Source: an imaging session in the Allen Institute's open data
# Visual cortex in a mouse that answers with its feet

This mouse was supposed to lick when a picture changed, and by that measure it did poorly, catching one change in three. Its feet gave a different account. It ran two kilometres in the hour, and about 140 ms after most changes it began to brake, whether or not a lick followed. Primary visual cortex (V1) signalled the missed changes as clearly as the rewarded ones.

The braking exposed two things about the circuit. One of the eight pictures almost never stopped the mouse, and it was the picture whose change signal reached V1 late. And a narrow band of cortex about 250 µm down, the busiest in the column during running, lost that activity when the mouse stopped.

## The circuit and the experiment

V1 receives the eye's signals through the thalamus, chiefly in layer 4. Layers 2 and 3 above it pass them to other cortical areas, and layer 5 below it sends output to the midbrain and other subcortical targets. Responses in V1 weaken when a stimulus repeats, and in mice they also depend on locomotion.

The animal was a six-month-old female in a training stage of the Allen Institute's change-detection task. A natural picture appeared for 250 ms, followed by 500 ms of grey, over and over. After an unpredictable number of flashes another picture took its place, and a lick 150–750 ms later earned water. The hour held 316 changes, of which 13 came with free water and were not scored. Five minutes of grey came before and after, and a short film closed the session.

A fast calcium indicator, jGCaMP8s, was confined to the cell bodies of excitatory and inhibitory neurons alike. The recording followed 3,888 cells in a column 400 µm wide, at eight depths from 45 to 319 µm, each sampled 9.5 times a second. Finer timings come from averaging many flashes and are good to about 25 ms. Cell bodies were smallest at 202–241 µm and largest at 319 µm, so the column may reach through layer 4 to the top of layer 5. That assignment is a guess, and depths are used below. Activity is given as percent change in fluorescence (ΔF/F) from a baseline that is not silence, and differences in percentage points. All measurements come from this one session.

## 1. Most misses are not failures of V1

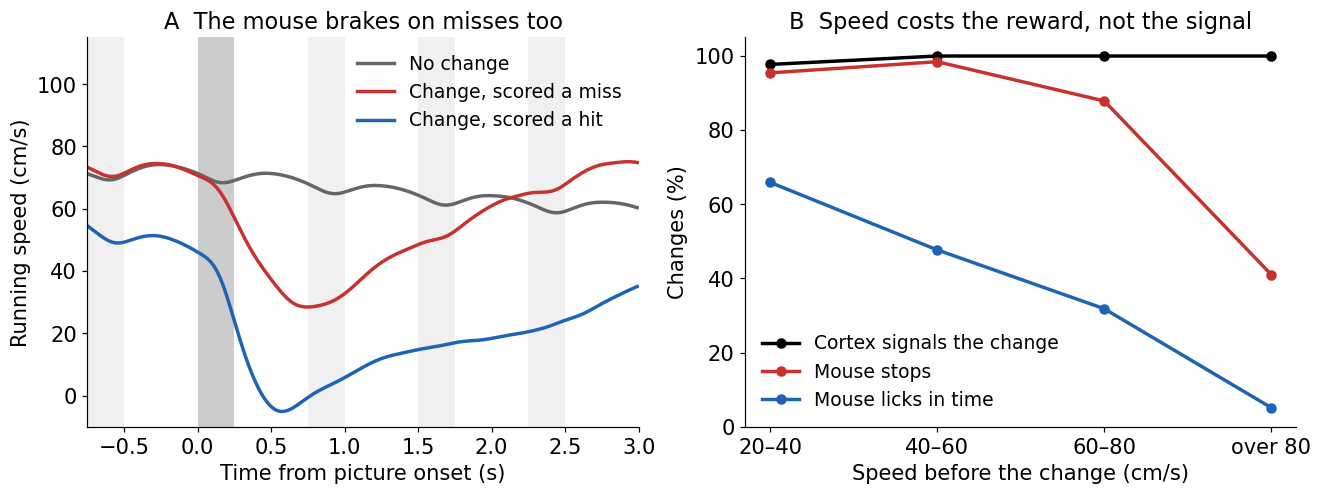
*A: running speed around a change; shading marks the flashes. B: outcome by speed before the change, leaving out the one picture the mouse ignored.*

The mouse licked in time on 97 of 303 scored changes (32%), and on 5 of 42 sham changes. Its median speed was 60 cm/s. Counting a loss of more than 60% of its speed as a stop, it stopped for 70% of the changes it met while running and for only 3% of repeated flashes. It stopped on 112 of 201 such misses, and 46 misses ended in a lick that was less than 750 ms too late.

This mouse hardly ever licked on the run: 98% of its licking bouts began below 20 cm/s. Success fell steeply with speed. It earned the reward on 66% of changes met at 20–40 cm/s and on 5% of those met above 80 cm/s. Even at those top speeds a change took 47 cm/s off its pace, against 4 cm/s for a repeat.

V1 made no such distinction. In 36% of cells a changed picture drew a larger response than the same picture repeated, and in 2% a smaller one. A readout of the population 140–245 ms after onset, tested on held-out flashes and allowed 5% false alarms, found 85 of the 86 hits and all 201 misses met while running. It did as well when the mouse kept running, so it was not merely reading the brake.

The likely bottleneck lies after vision, between braking and licking. The time needed to halt can be only part of it. More than half of the stops on missed changes brought no lick at all, although the mouse was typically below 20 cm/s within half a second. Fast running may also mark moments of low interest in water. Either way, the lick score understates what this animal detected.

## 2. The mouse ignores the picture whose change signal comes late

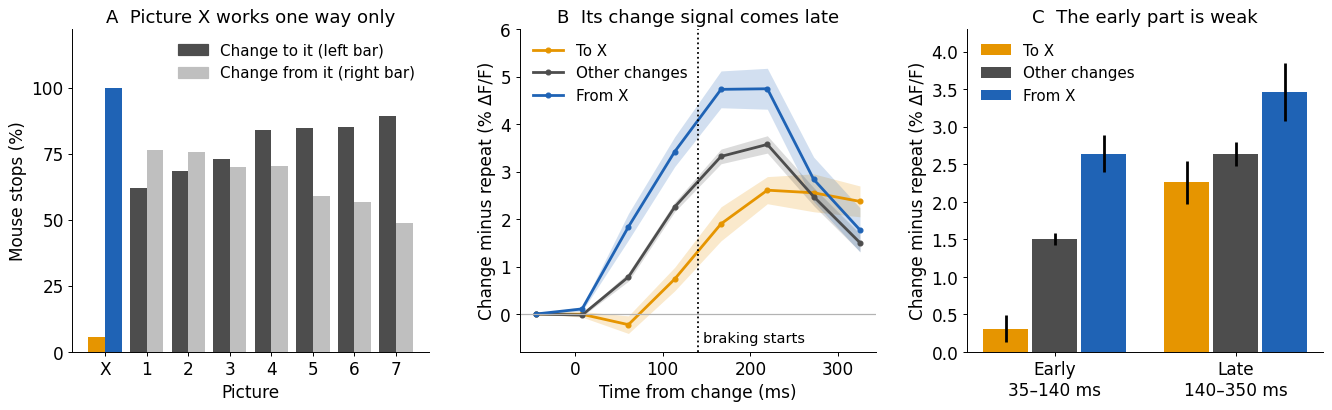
*A: stops after changes to and from each picture. B and C: the extra population activity caused by a change, with standard errors.*

One picture, here called X, worked in only one direction. When it replaced another picture, the mouse stopped on 2 of 35 occasions. When another picture replaced it, the mouse stopped on all 37, helped by a lower starting speed of 57 cm/s. Other changes stopped it 75% of the time. Running speed does not explain the blind spot, since it averaged 68 cm/s both before changes to X and before those other changes.

V1 showed the same asymmetry in its first response, 35–140 ms after onset and before braking began. An ordinary change added 1.5 points to the mean activity of all cells. A change away from X added 2.7 points, and a change to X added only 0.3. The shortfall appeared in upper, middle and deep cells and in both halves of the hour.

Then the cortex caught up. Between 140 and 350 ms, a change to X added 2.3 points, close to the 2.6 of an ordinary change. The population readout found only about half of the 35 changes to X from the early activity, against 87% of the rest, but it found virtually all of them a tenth of a second later. The information was present in V1 with half a second left in which to lick, and the mouse did not use it.

Other work offers a mechanism. Mice in this task often detect a change better in one direction than the other, and a model with depressing synapses partly reproduces that (Hu et al., 2021, PMC8480767). A picture that drives its inputs weakly would stand out little on arrival, and would leave them fresh for its successor. The first 80 ms of activity in visual cortex can also suffice for a mouse's decision (Resulaj et al., 2018, PMC5902162). A reasonable guess is that this animal's brake listens to the first volley alone.

That guess rests on a single picture. Among the other seven, the size of the early signal did not predict braking, either between pairs of pictures or from trial to trial. The brake could also be driven by a parallel route, such as the superior colliculus, that shares the same weak input.

## 3. A stop quiets the busiest band of cortex

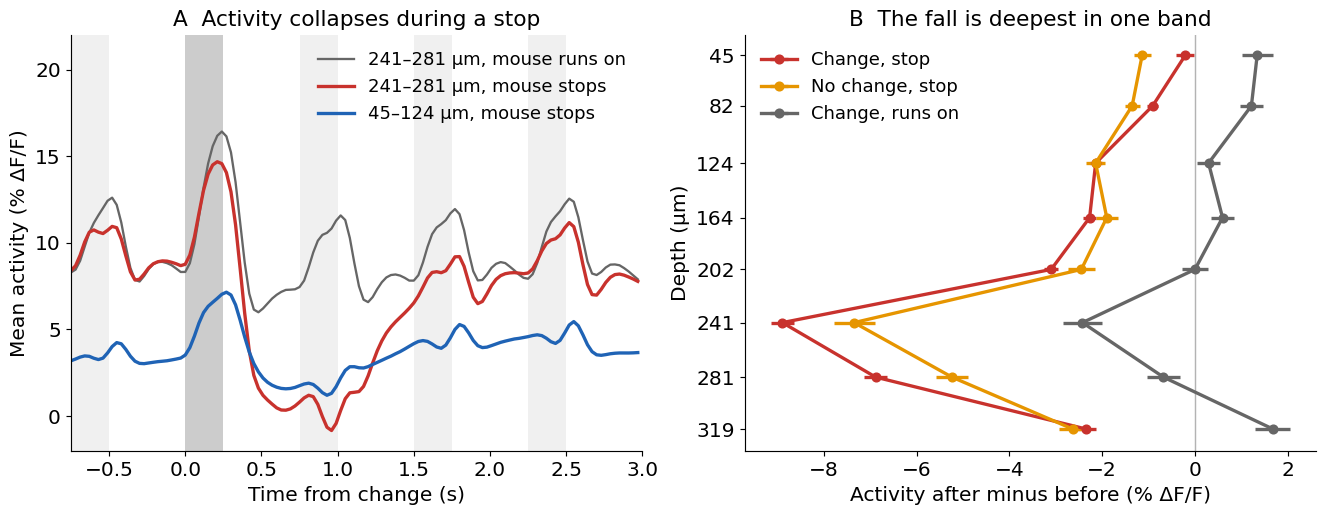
*A: mean activity around a change. B: activity about 0.45–0.75 s after a flash, relative to just before it, at each depth.*

While the mouse ran, the cells at 241 and 281 µm were the most active in the column, even between flashes. Their mean activity hardly varied between about 35 and 100 cm/s. When the mouse stopped for a change, they first gave their visual response and then fell from a starting level of 8.7% to 0.7%. Most of the fall was over by 450 ms, and activity recovered in about two seconds as running resumed.

In this band 67% of cells fell reliably and 2% rose. In the top three planes 27% fell and 8% rose. The drop was 3.1 points at 202 µm and 8.9 points only 39 µm deeper. By 319 µm it had shrunk to 2.4 points.

The band lost most largely because it had most to lose. Cells that held above 6% between flashes during running made up 60% of the band, but only 15% of cells at 124–202 µm. In both places such cells lost about 10 points at a stop. The sharp upper border thus marks where these busy cells become common.

The collapse belonged to the stop. It measured 8.0 points over 207 stops for a change, 7.3 points when no lick or water followed, and 6.4 points when the mouse stopped without any change. When a detectable picture changed and the mouse ran on, the band lost only 1.7 points.

Braking could shift the brain under the microscope, but that fits poorly. A shift of focus should brighten some cells and dim others, and a shadow from blood should not spare the deepest plane. The effect also outlasted any jolt. Through one half-minute rest the band averaged about 5.5%, against nearly 10% during running, while the planes above it were no less active than usual.

Locomotion is known to raise responses in the visual thalamus as well as in V1 (Aydın et al., 2018, PMC6242985). If the band is the thalamic input layer, it may be reporting a loss of that drive. It does not simply track the wheel, however. Seven more gradual halts in front of the plain grey screen, most of them over within about a second, at first lowered it by less than one point on average. In the one pause that lasted five seconds it sank from 9% to 2%, so pictures may not be needed. The band could be following arousal, pupil size or eye position as these change with running, and no eye measurements were available.

## 4. Repetition strips most of the early response from the upper cells

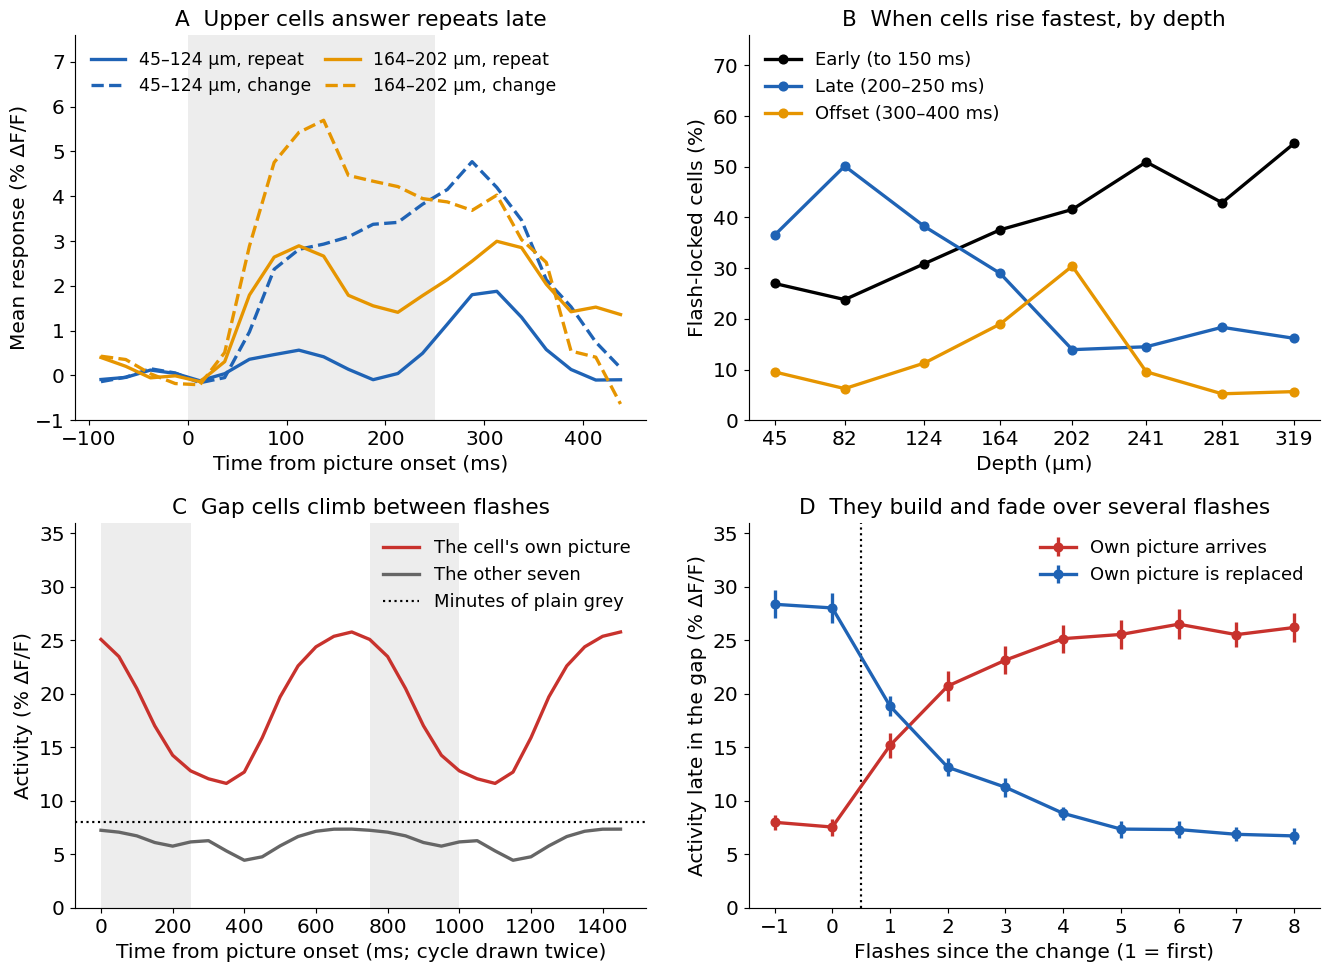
*A: responses to repeated and changed pictures. B: timing of the steepest rise on repeats. C and D: cells that are most active in the grey gap; D uses only changes through which the mouse kept running.*

Most cells followed the flashes. In 88% the time course repeated across separate halves of the trials, against about 1% when flash times were scrambled. The share rose from 51% at 45 µm to at least 98% from 241 µm down.

A repeated picture drove the column in two waves, peaking near 110 and 300 ms. The second began at about 220 ms, while the picture was still on, so it did not start as a response to the picture's disappearance. Its rise came mostly from cells that had barely answered the onset, although the early cells stayed active and about a third of them rose again.

The upper cells, at 45–124 µm, all but skipped the first wave. Their early response was roughly 0.4 points for a repeat and 2.0 points for a change, a four- to fivefold difference. Deeper cells differed by only 1.6 to 1.9 times. A change added a similar one to two points at every depth, so the upper cells stood out for how little they answered a repeat. A change also altered timing: 348 late-responding upper cells reached half their peak at about 240 ms on repeats and at 160 ms on changes.

This adaptation took a single flash. When the mouse ran through a change, the population response to the second flash was already within about half a point of its settled size at every level of the column. When the mouse stopped, the second response of the deeper cells was much smaller still, which could easily be mistaken for stronger adaptation.

The pattern suggests that deeper cells keep reporting the picture, while the upper layers pass on little of the first response to what was just seen. Depressing synapses, a higher firing threshold or fast inhibition could do that, with the late wave escaping as inhibition fades. The spacing of the waves also resembles the 5 Hz rhythm that familiar stimuli evoke in V1 (Gao et al., 2021, PMC8018737), though two peaks do not establish a rhythm.

Cells that answered the end of the picture had a depth of their own. Those rising fastest 50–150 ms after it vanished made up 30% of flash-locked cells at 202 µm, but only 6% at 82 µm and 5–10% from 241 µm down. They thus sat directly above the band that collapsed during stops. A distinct transient input to that depth is one possible cause.

## 5. Suppressed cells carry the picture across the grey gap

Many cells lost activity while a picture was on. At least one picture pulled down 20–31% of cells in the upper five planes and 55–63% in the lower three.

For 587 cells, 15% of the total, the cycle was fully inverted: they peaked late in the grey gap. They were at least twice as common at 241–281 µm (22%) as in the top planes. Each had a preferred picture, though more than half also answered at least one other. On trials not used to select them, their activity sank to 12% just after the preferred picture and climbed to 26% by the time it was due again. With the other seven pictures they averaged only 7%, about the 8% they held during minutes of plain grey.

These cells were therefore doing more than returning to rest. The gap after one particular picture drove them to three times their usual level. Lingering calcium cannot produce a rising signal, and the climb alone identified the picture in 90% of held-out gaps, where chance is 12.5%. Running speed identified it no better than chance.

This trace was slower than the adaptation of the flash response. After a cell's picture arrived, its gap activity went from about 8% to 15, 21, 23 and 25% over four flashes. After the picture was replaced, it faded from 28% to 19, 13, 11 and 9%. For about two seconds the population held the old picture and the new one together, provided the mouse ran on. A stop interrupted the trace, leaving only 4% in the first gap after a cell's picture arrived.

The simplest explanation is a neural afterimage. Cells suppressed by a pattern would rebound when it goes, and more strongly as adaptation accumulates, perhaps as early as the retina. A learned expectation of the next flash would look similar, and no flashes were omitted to test it. Earlier modelling favoured synaptic depression over persistent activity as the memory used in this task (Hu et al., 2021). Here picture-specific activity does span the gap, but nothing shows that the mouse relies on it.

## 6. Over the hour, the floor rises and changes stand out more

With picture and running speed held equal, the mean rise evoked by a repeat shrank from 2.4 to 1.5 points across the hour. The rise evoked by a change stayed level, at 4.5 and then 4.4 points, although that trend is less precisely known. The extra activity that marks a change thus grew from about two points to about three. Picture preferences largely persisted, correlating at 0.80 between the first and last quarters.

For the column as a whole, repeats did not fade. The level reached during a repeat stayed near 7%, while activity just before each flash rose by more than a point. That floor rose most at 241–319 µm, by two to three points. These planes also brightened by 6–10% although the focus drifted by no more than 1.5 µm, so the cause could be more background firing or a slow change in the fluorescence itself. The upper cells did fade without a rising floor, from about 0.9 to 0.5 points, and slow habituation is a plausible cause there.

Behaviour did not profit from the sharper contrast. Leaving X aside, the hit rate was 42% in the first quarter and 29% in the last, a difference within chance, while speed before changes rose from 50 to 69 cm/s.

## 7. A film seems to capture a rhythm in the running

On the grey screen after the task, the mouse ran in slow surges of its own, easing off about every 35 seconds. Then a 30-second film played ten times, with no reward and no licking, and the cycle deepened and fell into step with it. The mouse averaged 88 cm/s through the middle of the clip and 23 cm/s in its last three seconds. From the second showing on, it halted or nearly halted around the end of every loop.

Its speed profile correlated at 0.41 between showings, but the cycles on grey had been just as regular. The shift to the film's period is the better evidence that the film set the pace. The slowing took several seconds, unlike the abrupt brake of the task. Whatever its cause, V1's responses to the film cannot be cleanly separated from its responses to running.

After the first showing, every plane was also 4.5–7% dimmer than during grey, comparing periods of running. This looks like widespread suppression, but even the least active cells dimmed by 4%. Changes in blood volume can produce signals as large as those of activity sensors (Yogesh et al., 2025, PMC12119086), and they are the more cautious explanation for much of this slow dimming.

## What the column does

In this animal V1 separates a new picture from a repeated one within about a tenth of a second, most sharply in its upper cells. Deeper cells keep reporting the picture, and a suppressed minority holds a slower trace of it between flashes. Within a second of a change, the mouse's own reaction has moved the 241–281 µm band further than the new picture did. Which cell types fill these roles, and whether the early volley causes the brake, remain open.

